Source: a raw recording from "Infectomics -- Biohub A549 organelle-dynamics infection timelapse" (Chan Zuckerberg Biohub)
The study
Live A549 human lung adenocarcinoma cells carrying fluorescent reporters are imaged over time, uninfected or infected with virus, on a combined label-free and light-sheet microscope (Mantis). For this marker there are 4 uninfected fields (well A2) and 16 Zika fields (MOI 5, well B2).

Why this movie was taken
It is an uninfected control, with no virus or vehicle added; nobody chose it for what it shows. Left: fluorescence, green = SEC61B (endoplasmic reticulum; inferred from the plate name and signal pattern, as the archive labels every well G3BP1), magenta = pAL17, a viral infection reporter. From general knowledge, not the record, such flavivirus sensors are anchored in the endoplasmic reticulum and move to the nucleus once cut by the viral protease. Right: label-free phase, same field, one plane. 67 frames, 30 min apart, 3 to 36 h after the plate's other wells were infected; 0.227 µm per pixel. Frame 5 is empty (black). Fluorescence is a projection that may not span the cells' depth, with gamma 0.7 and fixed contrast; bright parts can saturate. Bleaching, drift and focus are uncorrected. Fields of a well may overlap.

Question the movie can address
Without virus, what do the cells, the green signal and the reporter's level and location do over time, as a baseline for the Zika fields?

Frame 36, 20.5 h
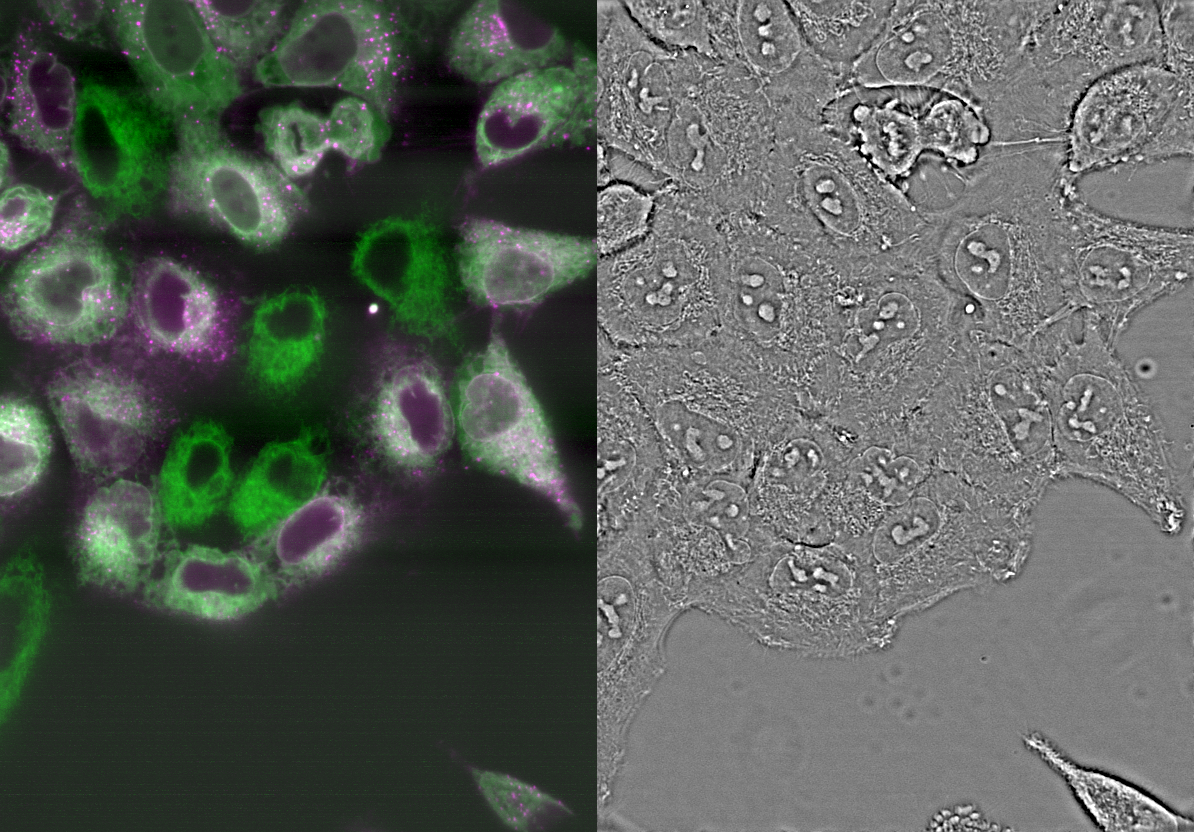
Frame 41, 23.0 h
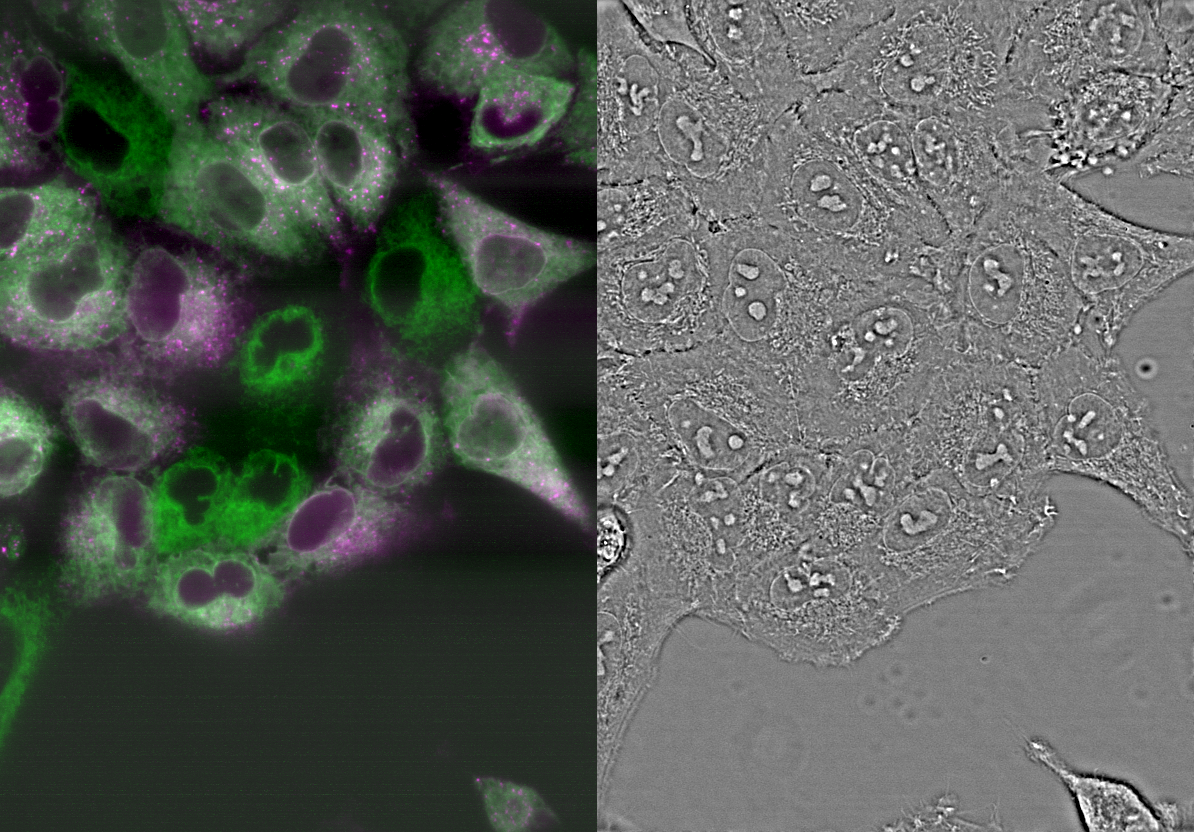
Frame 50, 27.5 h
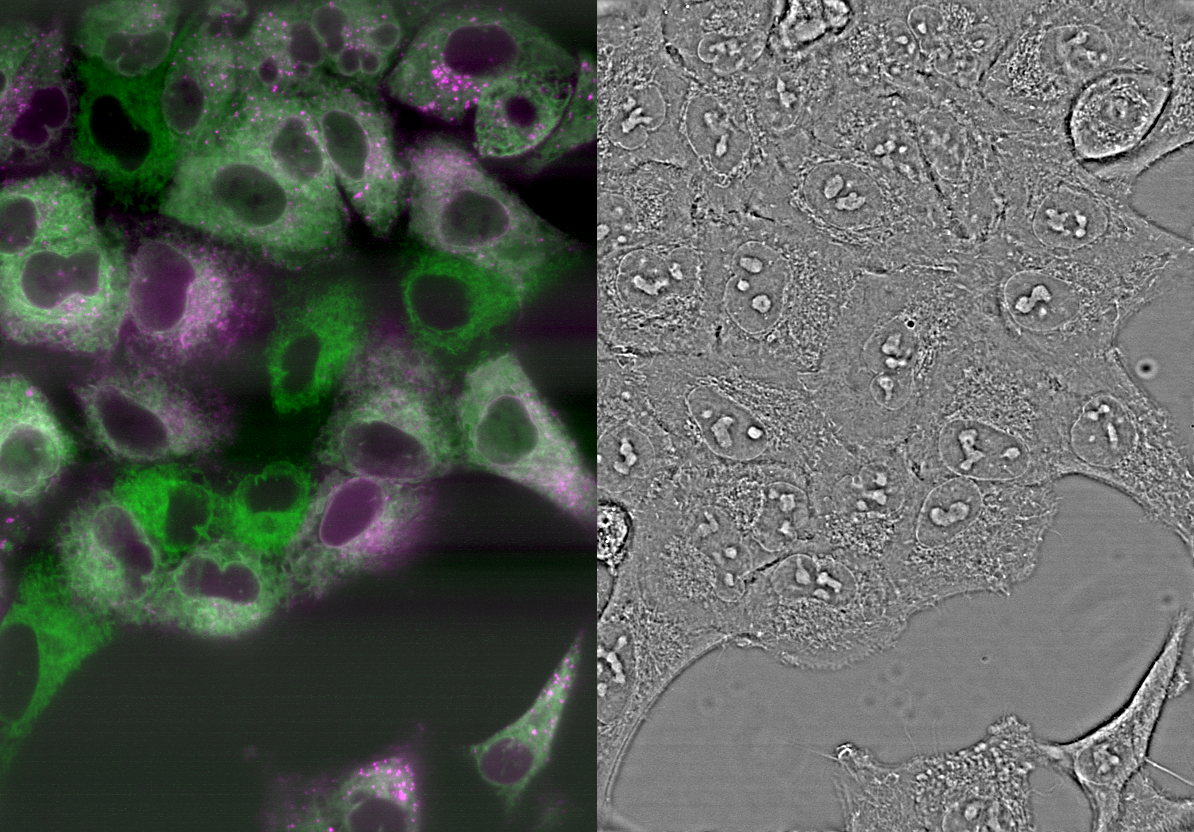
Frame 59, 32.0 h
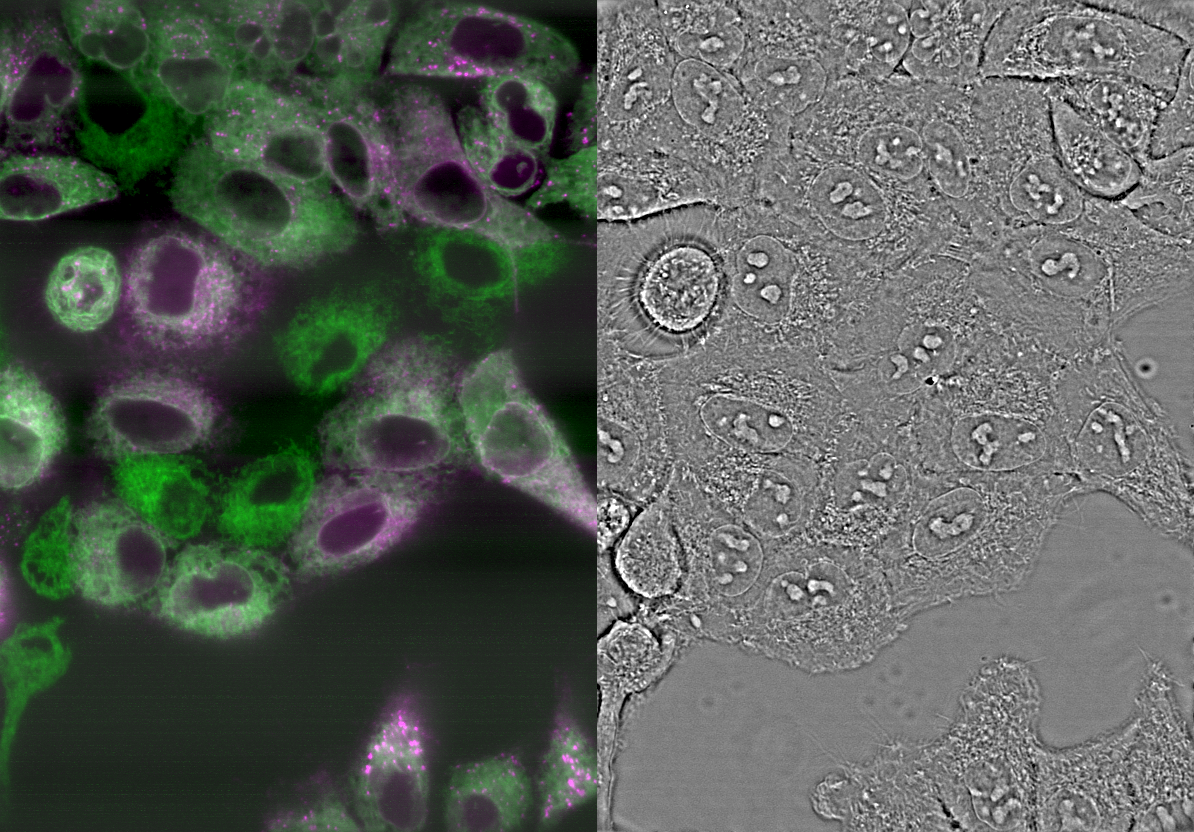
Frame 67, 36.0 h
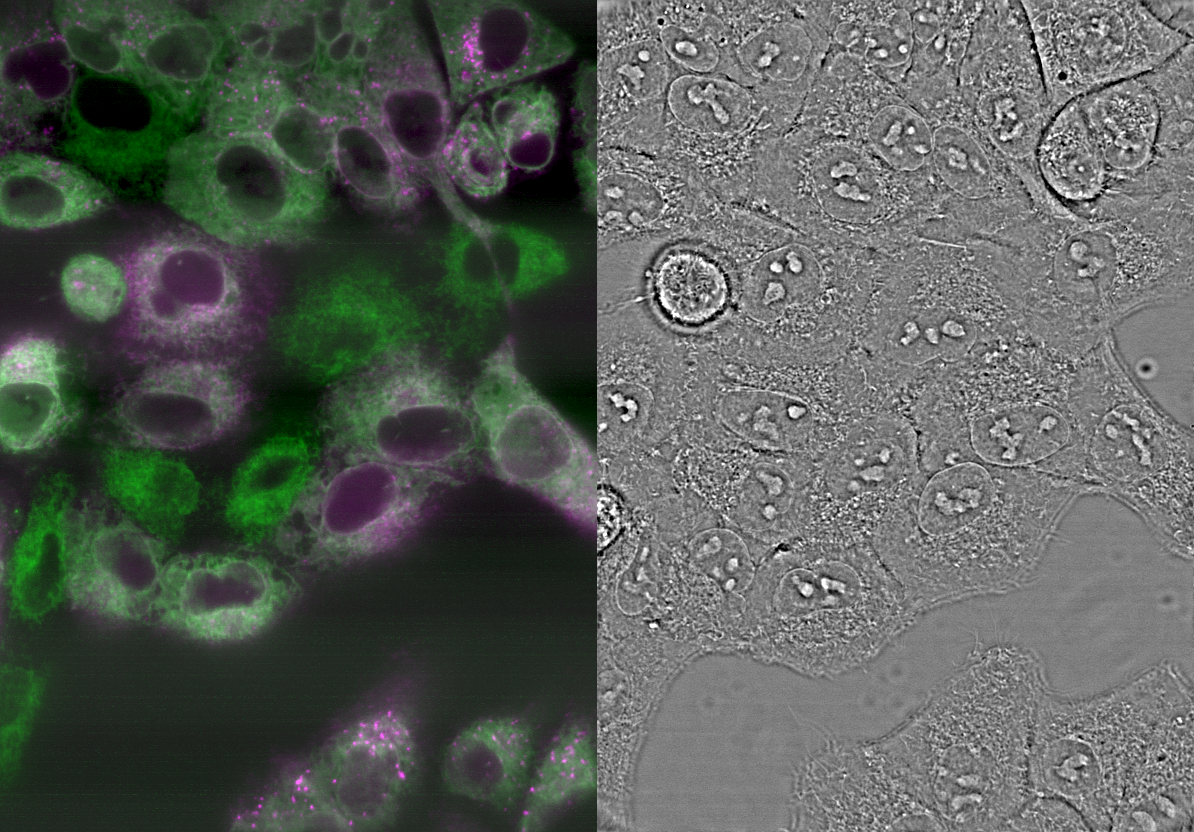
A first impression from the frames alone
Mitoses seem slower and more irregular late in the recording, with a clean SEC61B-dominant division as an exception. Seen: divisions up to about 21 h give daughters within roughly 0.5-1 h of losing the nuclear outline. Later, the second top cell is round at 25.5-26.0 h and its daughters hold several nuclear bodies. The upper-right cell takes about 2 h (28.5-30.5 h) and its daughters stay compact with lobed nuclei. The left-hand cell, without a nuclear outline from 31.5 h, has not divided by 36.0 h. The SEC61B-dominant left-border cell, with almost no pAL17, divides promptly at 31.0-32.0 h. Inference: cumulative light dose, replication stress or reporter burden could delay mitosis, and the exception hints at dependence on reporter load. The sample is very small, and early pAL17-bearing cells divided normally.

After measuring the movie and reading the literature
Slow late cell divisions are mostly chance
In this uninfected movie four of the last five scored divisions were slow, against none of the six before, but in three sister fields slow divisions were as common early (3 of 21) as late (3 of 18) and duration did not follow the amount of viral reporter, so the trend is most likely chance variation among abnormal cancer cells.

A dividing human cell normally loses its nuclear envelope and becomes two cells within about an hour. The first reader noticed that late in this uninfected A549 movie several cells took longer and produced misshapen nuclei, and suggested light damage, replication stress or reporter burden. The tests of cause, unilluminated and reporter-free cells, do not exist in these data; what can be tested is whether duration follows time or reporter level.

The slow divisions are real. In phase and fluorescence, a top cell takes about 1.5 h and yields daughters with several nuclear bodies; the upper-right cell takes 2 h; the left-hand cell loses its envelope at 31.5 h and is still one sphere at 36 h. In this field slow mitoses (1.5 h or more) number 0 of 6 early and 4 of 5 late, a test run on the data that suggested it.

The contrast in quality is weaker. At least 2 of the 6 early divisions, in cells with almost no reporter, also gave multi-bodied or lobed nuclei, and the clean late exception gave an indented nucleus. Two of the four slow cells looked abnormal hours earlier, but other misshapen cells divided on time, so this is not a rule.

The other uninfected fields supply 39 more mitoses. Slow ones are 3 of 21 before 21 h and 3 of 18 after. One took 2.5 h from 7.5 h, with fragments in its daughters; a doubtful edge cell stayed round from 11.5 h. Over all 50, duration does not follow time (rho 0.02, p 0.89; stratified p 0.72), pAL17 (rho 0.14, p 0.33) or pAL17 relative to SEC61B (rho 0.08, p 0.60).

Against my reading: field other2 leans the same way as the main movie (0 of 9 versus 2 of 5), all fields give 3 of 27 versus 7 of 23 (p 0.15), and dropping the doubtful cell gives 2 of 26 versus 7 of 23 (p 0.06). A mild late excess is therefore not excluded. Scoring was unblinded, at 30-min steps, in one well. Projection could exaggerate the number of nuclear bodies, but hardly the longest arrests.

Best explanation (inference, about 70%): ordinary variability of division among these already heterogeneous tumour cells. Light-prolonged mitosis (PMC10620154, PMC12738901) and micronucleated cells giving micronucleated daughters (PMC2851613) are known. The record reports none of this.

Practical use: uninfected cells here include mitoses of 2 h or more (4 of 50, one doubtful) and multi-bodied daughter nuclei, so such events in the Zika fields should not be credited to virus without counting.

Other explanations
1) Cumulative light dose or other time-linked stress (replication stress, crowding, medium): about 20% as a contributor. For: main-field trend, same lean in other2, 2/26 versus 7/23, and light-prolonged mitosis is established (PMC10620154, PMC12738901). Against: no trend over 50 mitoses; slow starts at 7.5 and possibly 11.5 h; fast ones at 31-35.5 h. Decisive test (unilluminated cells) cannot be run; uniform slowing is untestable.
2) pAL17 burden: under 5%. Level versus duration rho 0.14, p 0.33 (main alone 0.34, p 0.30); slow versus fast medians 0.166 versus 0.152, p 0.84; pAL17/SEC61B ratio rho 0.08, p 0.60 (main alone 0.40, p 0.22). The main-field lean is in the proposed direction but not significant. Low-ratio quartile (13 cells) has 4 slow. Levels are crude disc means from display data, some saturating.
3) SEC61B load: about 5%. rho 0.11, p 0.44 (main alone 0.38, p 0.25).
4) Sampling, focus or projection artefact: 30-min frames can turn 0.6 h into 1 h and blur the 1.5 h cut, and a projection or single phase plane can hide daughters stacked in depth or make one lobed nucleus look like several bodies. It is unlikely to make the 2 h or >=4.5 h cases, which stay single in both channels. The left cell may be dying or slipping: its membrane-poor centre fills in by about f65.

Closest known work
Nearest, PMC10620154 (opened, passages): strong illumination prolongs breakdown-to-segregation in RPE1 (about 20 to 29 min); its Fig. 2b caption plots entry time against mitotic duration, the same test. Differs: controlled doses, 3-min frames, untransformed cells. I did not read its stated result for that plot. Nothing new is left beyond a count of slow mitoses in these four A549 fields.
PMC12738901 (opened, passages): PhotoFiTT, dose- and wavelength-dependent mitotic delay scored by rounding; has unexposed controls.
PMC2851613 (opened, passages): HeLa under hydroxyurea; micronuclei form after mitosis and micronucleated cells more often give micronucleated daughters. Drug-induced, chromatin-labelled.
PMC9066052 (abstract only): ER ensheathing misaligned chromosomes delays mitosis; not shown here.
PMC3208627, PMC9957731 (abstracts only): tetraploid and giant cancer cells with abnormal mitoses.
My searches returned nothing on SEC61B or pAL17 expression and mitotic timing in A549.

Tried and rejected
- Automated rounding detector from phase energy: too noisy (retracting edges and debris score as round), used only to find cells.
- The mitosis list is not exhaustive: sister fields were searched from frame 8 on contact sheets; edge cells and doubtful early main-field events (e.g. a rounded top cell near f3, a blebbing cell at f10) were left out.
- First pAL17 measurement with automatic re-centring slid off some cells; redone with hand-set centres. Both give no significant relation.
- Long-lived round objects: other3 bottom left (f31-67, no clear fluorescence at its position) left out as probably floating or dead, though it could be an arrested cell; other2 right-hand compact cell not counted because nuclear structure stays visible.
- Further viewing of the border cell, the 2.5 h cell and the Zika field failed: no more pictures.

